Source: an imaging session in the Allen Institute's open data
# Held down by pictures: VIP interneurons in the visual cortex of a running mouse

For an hour, a mouse watched photographs flash on a screen while 46 inhibitory neurons in its primary visual cortex stayed mostly quiet. Then the photographs stopped. The mouse ran on at much the same speed in front of a blank grey screen, and within four seconds the cells' fluorescence had nearly tripled. The largest response of these visual cortex cells was to having nothing to look at.

That event suggests a way to read the whole session. Running pushes these cells up, pictures hold them down, and each gap between pictures lets them partly escape. Two things make the story richer. The escape in long gaps grew almost fivefold during the hour. And the cells did not act as a single unit: each photograph left its own pattern of more and less active cells across the cortex.

## The cells and the experiment

The cells make vasoactive intestinal peptide (VIP). Other work has shown that VIP interneurons inhibit somatostatin interneurons, which in turn inhibit the dendrites of excitatory pyramidal cells. Active VIP cells can therefore raise the gain of the local circuit. Somatostatin cells inhibit VIP cells in return, so the two work like a seesaw. Locomotion and weak visual input favour the VIP side, and high contrast favours the somatostatin side (Millman and colleagues, eLife, 2020). Only VIP cells were recorded here, so everything said below about their partners is inference.

The recording comes from the Allen Institute's Visual Behavior project. A 137-day-old male mouse carried the calcium indicator GCaMP6f in its VIP cells. One plane, about 350 by 400 µm and 175 µm deep in layer 2/3, was imaged 31 times a second. Of the 46 sources called cells here, 33 stood out clearly from their background. Some of the rest are probably dendrites or cell bodies out of focus. "Activity" means fluorescence above a cell's resting level, in percent, and changes in it are given in percentage points.

One of eight photographs appeared for 250 ms, followed by 500 ms of grey, and repeated until it was swapped for another. Licking after a swap earned water. On 124 occasions a flash was omitted, which stretched the grey gap to 1.25 s. Five minutes of grey came before and after the task, and ten showings of a 30-second film ended the session.

These photographs were the mouse's second set, once new but now seen in five earlier sessions. The mouse was impulsive, cutting short 87% of trials by licking early. It caught 86 of 113 changes, typically in 0.40 s. Over the hour it licked less and ran more, and its pupil widened.

## 1. A blank screen releases every cell

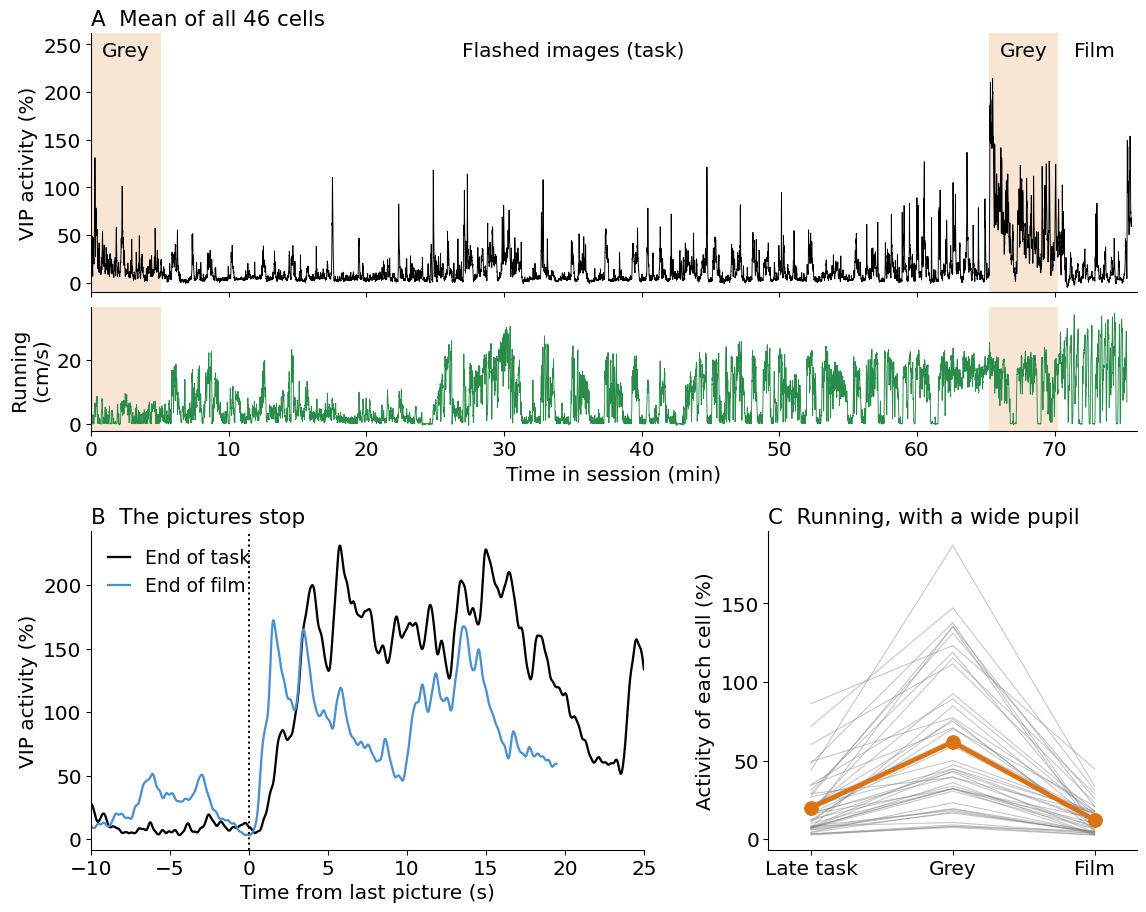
*A: mean activity and running speed through the session. B: the end of the task and the end of the film. C: each cell (grey) and the mean (orange) during fast running with a wide pupil.*

Activity averaged 12% in the last 15 s of the task and 176% from 3 to 18 s after the final image. Running speed averaged 18 cm/s in both periods. The surge then subsided, but activity still averaged 52% in the fifth minute of grey.

The difference held when behaviour was alike. During fast running with a wide pupil, activity was 21% late in the task, 63% on the grey screen after the surge had passed, and 12% during the later showings of the film. All 46 cells were more active on grey than in either of the other conditions, although the mouse ran fastest during the film. The first showing of the film was an exception, at 41%, perhaps because suppression takes time to build or because the film was briefly fresh.

Grey also favoured the cells before the task began. With the mouse nearly still, they averaged 16% on the opening grey screen and 5% in the first ten minutes of images. An hour of stimulation was therefore not needed for the effect.

The probable mechanism is the seesaw: pictures recruit somatostatin cells, which keep VIP cells from answering the drive that accompanies running. A second surge, from 19% to 98%, followed the end of the film, though the screen and the wheel were no longer being logged by then. So it does not take the end of a rewarded task to set one off. The overshoot could be a rebound from long inhibition or a reaction to any abrupt ending, and the session cannot separate these.

## 2. Short gaps need running, but long gaps do not

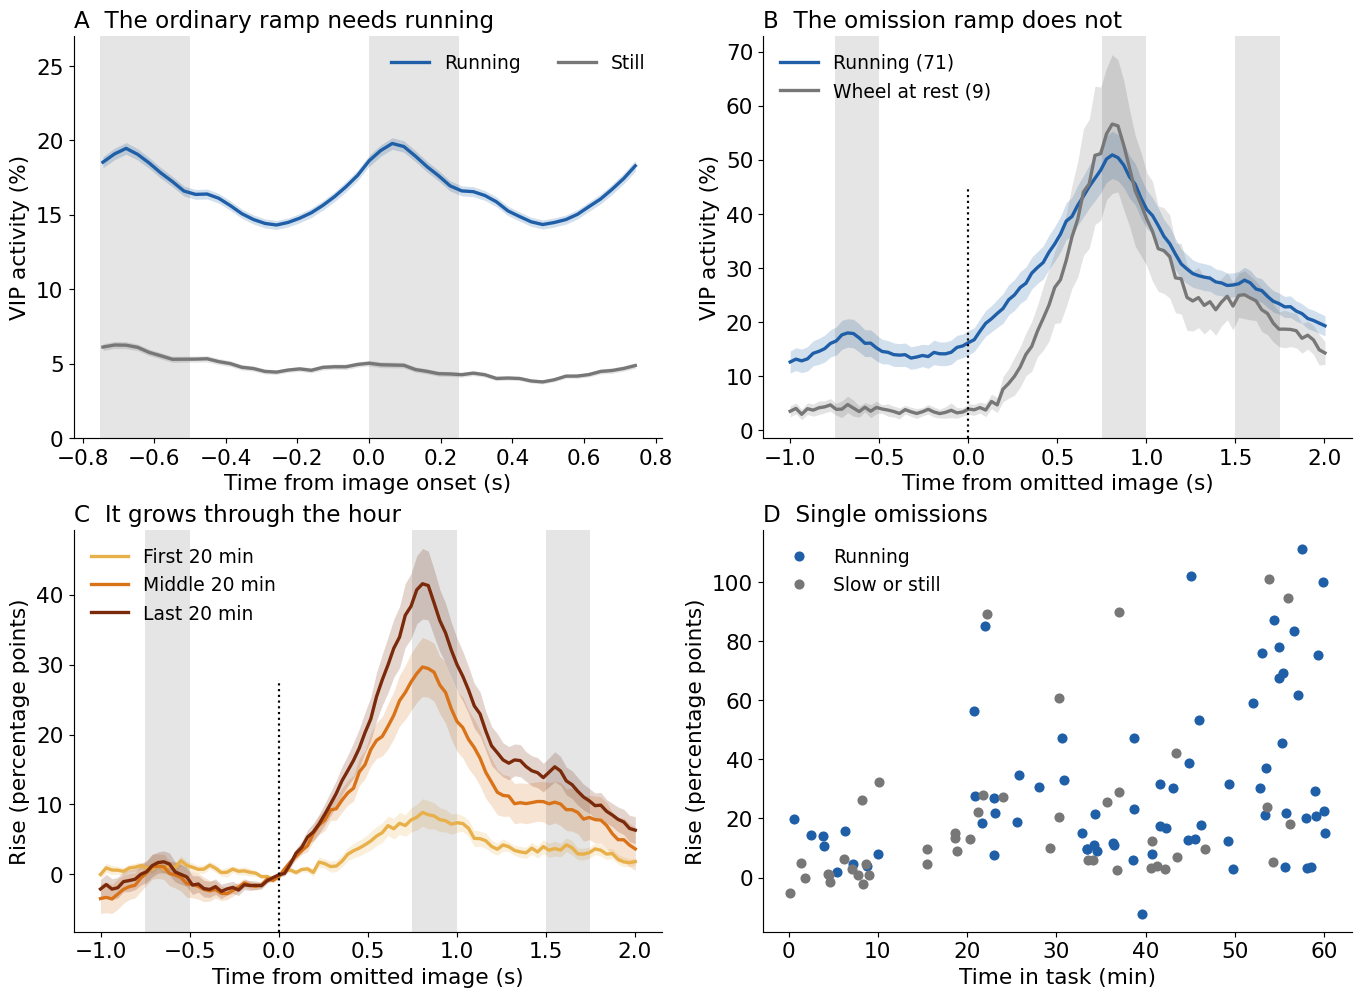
*Shaded bars mark images, dotted lines mark the omitted image, and bands show standard errors. A: ordinary flashes. B: omissions during running and at rest. C and D: the growth of the omission response.*

In the running mouse, the population began to climb about 250 ms after each image disappeared and turned down about 65 ms after the next one arrived. This ramp averaged 4.6 points and was reliable in 44 cells. In the still mouse it shrank to about half a point, too small to detect in most cells.

When an image was omitted, the climb went on until the next image cut it off. All 46 cells took part, rising by 26 points on average. Single omissions varied widely, with the middle 80% spanning 3 to 76 points. The surrounding tissue brightened only about a fifth as much as the cells, and neither running nor brain position shifted appreciably.

Such ramps are the known signature of familiar images. Novel images instead excite VIP cells and leave little response to omissions (Garrett and colleagues, eLife, 2020). Here only a handful of cells reliably kept rising during an ordinary flash, while 36 fell. By their sixth session, the once-novel photographs were being treated as familiar.

Unlike the short ramp, the omission ramp did not require running, although it tended to be larger at higher speeds (correlation 0.38). On nine omissions the wheel was at rest and the mouse did not lick, yet the cells rose by a median of 29 points, and three large bursts lifted the mean to 46. The cells started from a lower level and set off later, about 0.2 s after the image was due. None of the nine came in the first 18 minutes, when omissions did almost nothing if the mouse was nearly still.

One explanation would cover both states. Each image leaves behind inhibition that fades over about a second. With the extra drive of running, VIP cells cross threshold before the next flash. At rest they cross it only if the flash fails to come. This needs no prediction of the missing image, and it agrees with electrical recordings in which visual cortex neurons ramp straight through an omission (Nitzan and Buzsáki, Science Advances, 2025). The late start at rest would, however, also fit a true response to the missing image. Gaps of varied length would decide the matter.

## 3. The omission response grows almost fivefold in an hour

Omissions raised activity by 8 points in the first 20 minutes, 26 in the second and 37 in the last. Of the 46 cells, 45 responded more in the last period than in the first. The growth was uneven. The median response went from 5 to 22 to 23 points, and the late gain came mostly from very large bursts crowded into the final ten minutes.

Rising arousal explains only part of this. Among omissions during running, the response still went from 10 to 24 to 40 points, though the first figure rests on nine events. The correlation with elapsed time was 0.43, and remained 0.30 after allowing for speed and pupil size. Nor had the cells simply become brighter or more active overall. Their average level during fast running stayed at 19%, 20% and 18%. What changed was how sharply they rose in the gaps. The ordinary ramp during running also doubled, from 2.5 to 5.8 points, partly because the mouse ran faster.

The cause is open. The circuit may relearn the rhythm of these photographs each day, or slow adaptation may strengthen the rebound after each image. Motivation changed too: licks to unchanged images fell from 36% to 12% of opportunities, and the hit rate fell from 12 of 12 to 49 of 73.

The mouse was affected by omissions. It licked at 55% of the images that followed one, against 29% of ordinary repeats. But once time and arousal were allowed for, the size of the VIP ramp did not predict that lick (correlation 0.04).

## 4. Each photograph leaves a pattern across the cells

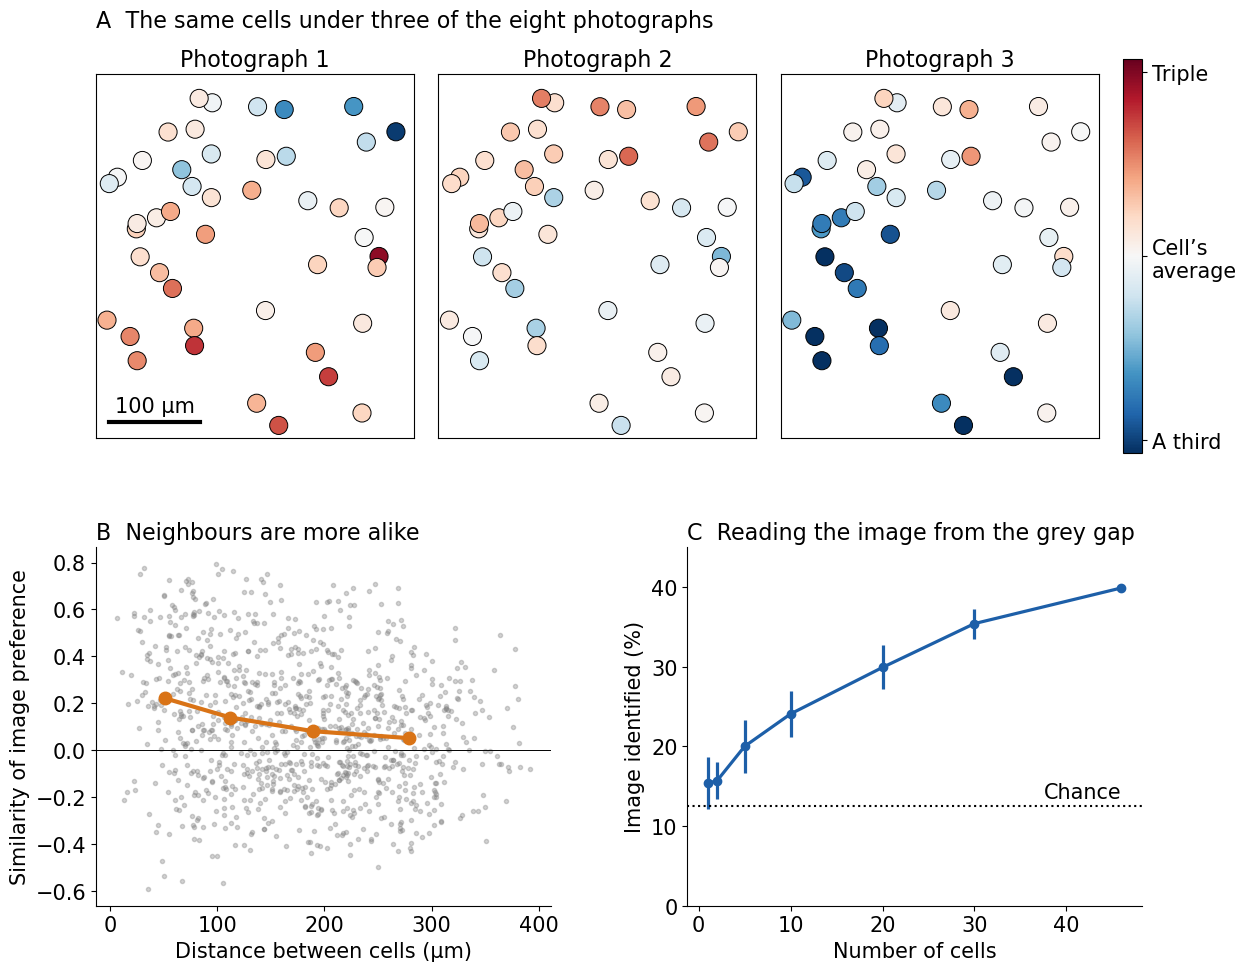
*A: activity in the grey gaps during running, relative to each cell's own average, for three photographs chosen to show the gradients. B: similarity of image preference for every pair of cells, with means in orange. C: accuracy for random groups of cells.*

VIP cells are often described as broadcasting one signal about the animal's state. Yet during running, 22 of these 46 cells held reliably different levels of activity depending on which photograph was being repeated. The differences were present in the grey gaps, when the screen itself was always the same.

The pattern in a single gap identified the photograph 39% of the time, on stretches of the session not used to learn the patterns. Chance is 12.5%, and shuffled labels never exceeded about 17%. The population's average level gave only 14%. Running, pupil, gaze, licking and brain motion together did no better than chance. Accuracy stayed at 38% using only the 33 clear cells, and also after removing the whole background signal. In the still mouse, with the cells nearly silent, it fell close to chance.

The pattern had a coarse geography. One photograph cut activity to about a third across one corner of the field and left the opposite side near its average. The image preferences of cells within 75 µm of each other correlated at 0.22, against 0.05 for cells more than 225 µm apart. The gradient persisted among the clear cells and after background removal. It was a tendency, and many close neighbours disagreed.

The pattern lingered, though this may be no more than calcium outlasting spikes. After a change, the fluorescence pointed to the old photograph for two more gaps and clearly favoured the new one only by the fourth. But roughly half of a burst's glow survives from one gap to the next, and once that was allowed for, the old photograph left no reliable trace even in the first gap. The same afterglow may explain why the image could still be identified in 28% of cases late in an omission, about a second after it was last shown.

The extra rise caused by the omission carried almost nothing about the image (14%). This agrees with reports from the same project that VIP omission responses are unspecific (Garrett and colleagues, bioRxiv, 2023; Najafi and colleagues, iScience, 2025). Here a largely unspecific ramp rode on an image-specific background.

A reasonable guess is that the geography follows the cortical map of visual space. Each patch of cortex sees a different part of the photograph, and its VIP cells would be held down according to the contrast there. Disinhibition would then be strongest where the picture is weakest. One test failed to support this: shifts of gaze should move the pattern, but knowing eye position did not help predict it. The cells' receptive fields were not measured.

## 5. Image changes lower activity, with or without reward

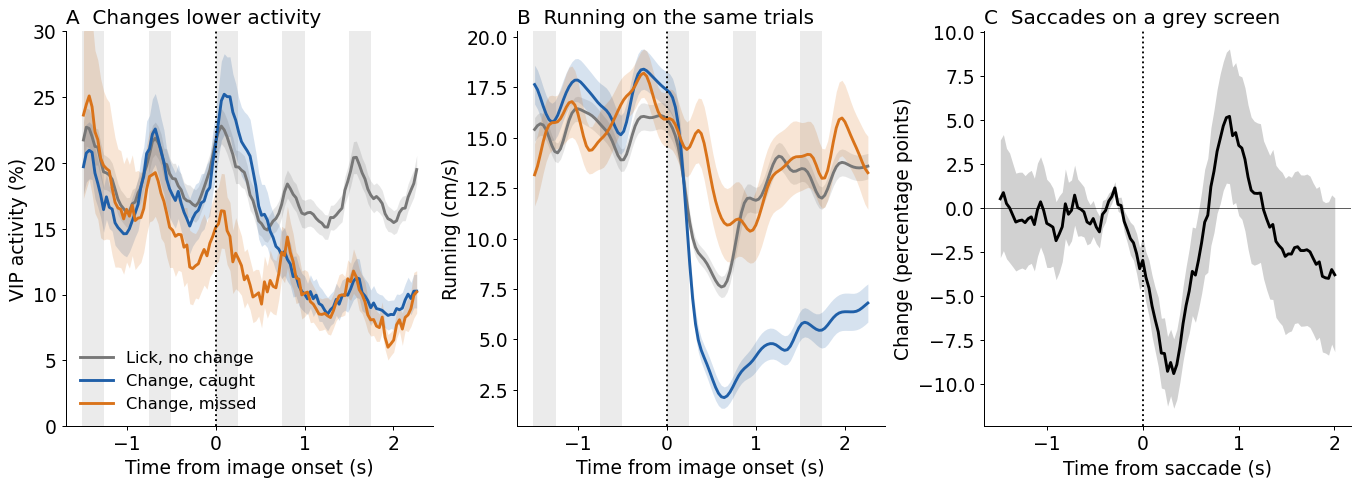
*A and B: activity and speed on trials that began with the mouse running. C: activity around 62 rapid eye movements, or saccades, on the grey screen after the task.*

The event the mouse was working for hardly excited these cells. In the first 0.4 s, a changed image added only about 2 points to the population's response. Activity then sank. On 56 caught changes during running, it fell from 18% beforehand to 10% one to two seconds later. Around reward, which always came with a change of image, 29 cells fell reliably and none rose. This contrasts with the cortex-wide activation of VIP cells by reward in mice learning an auditory task (Szadai and colleagues, eLife, 2022). An expected reward in a well-practised visual task may be a different kind of event.

The mouse brakes to drink, which accounts for some of the fall. But activity dropped to about the same level on 20 missed changes, when there was no water and the mouse slowed only from 16 to 13 cm/s. Licks at unchanged images barely moved it, from 19% to 17%. Over all these changes, behaviour and prior activity predicted a fall to 14%, and the cells reached 10%. The missed changes are the weaker evidence, because they are few and activity was already declining before them.

A possible reason for the extra fall is that a new photograph drives unadapted excitatory cells, which recruit more inhibition onto VIP cells. Activity just before a change did not predict whether the mouse would catch it.

## 6. Most cells carry the same news about running and arousal

During the task, 38 cells were reliably more active at higher running speeds. The population correlated about equally with speed (0.43) and pupil diameter (0.41), which were themselves closely linked (0.68). Its fluctuations trailed running by about 0.45 s, which includes the indicator's own delay, and led the pupil by about 0.4 s. That order fits a shared arousal drive, possibly cholinergic, that reaches the cortex before the sluggish iris responds.

The shared signals were highly redundant. With chance at 50%, one randomly chosen cell told running from stillness 65% of the time, ten cells 83% and all 46 cells 87%. For detecting an omission the figures were 70%, 81% and 86%. Image identity behaved differently, rising from 14% with one cell to 23% with ten and 39% with all, with no plateau. About ten VIP cells could give a downstream neuron most of the available news about state, whereas news about the picture is spread thinly over many.

On the blank screen after the task, saccades coincided with a dip of 8 points from a level of 63%, with 42 cells falling. The dip began just before the eye moved, reached its low point 0.3 s after, and rebounded at 0.9 s. There was no dip during the film. Visual cortex is known to receive a non-visual saccade signal from the thalamus (Miura and Scanziani, Nature, 2022), which could contribute. But saccades also sweep the screen's edges across the retina, and they often came with a break in stride. Without such a break the dip was 5 points and only marginally reliable.

## 7. A few cells stand apart

One cell tracked locomotion especially well during the task. It averaged 64% during running and 6% at rest, stayed active under every photograph, and alone told running from stillness 85% of the time, nearly matching the whole population. Yet even this cell was being held down, for it soared to about 290% when the images stopped. Another was strikingly selective for an interneuron, averaging 58% under one photograph and 4% under another.

Two cells went against the crowd. They alone were reliably, though only slightly, dimmer during running. They also largely sat out the surge after the task, reaching just 13% and 19%. Both were capable of large responses. One leapt to about 500% when the resting mouse made a small movement in front of the grey screen, then decayed over several seconds. A molecular subtype of VIP cell that prefers rest to running has been described in this area (Bugeon and colleagues, Nature, 2022). These two might belong to it, but their identity is unknown, and a slight shift of focus during running could cause so small a dimming.

## What the session adds up to

In this one mouse, VIP cells were most active when the animal was aroused and the screen was empty. Familiar pictures kept them far below that level, and the task's ramps were small beside the release that followed the last image. If the known wiring applies, this patch of cortex turns its gain up whenever input is lacking, and turns it down by different amounts in different places when a picture is present. Recording somatostatin cells alongside VIP cells, with mapped receptive fields and gaps of varied length, would test that account directly.

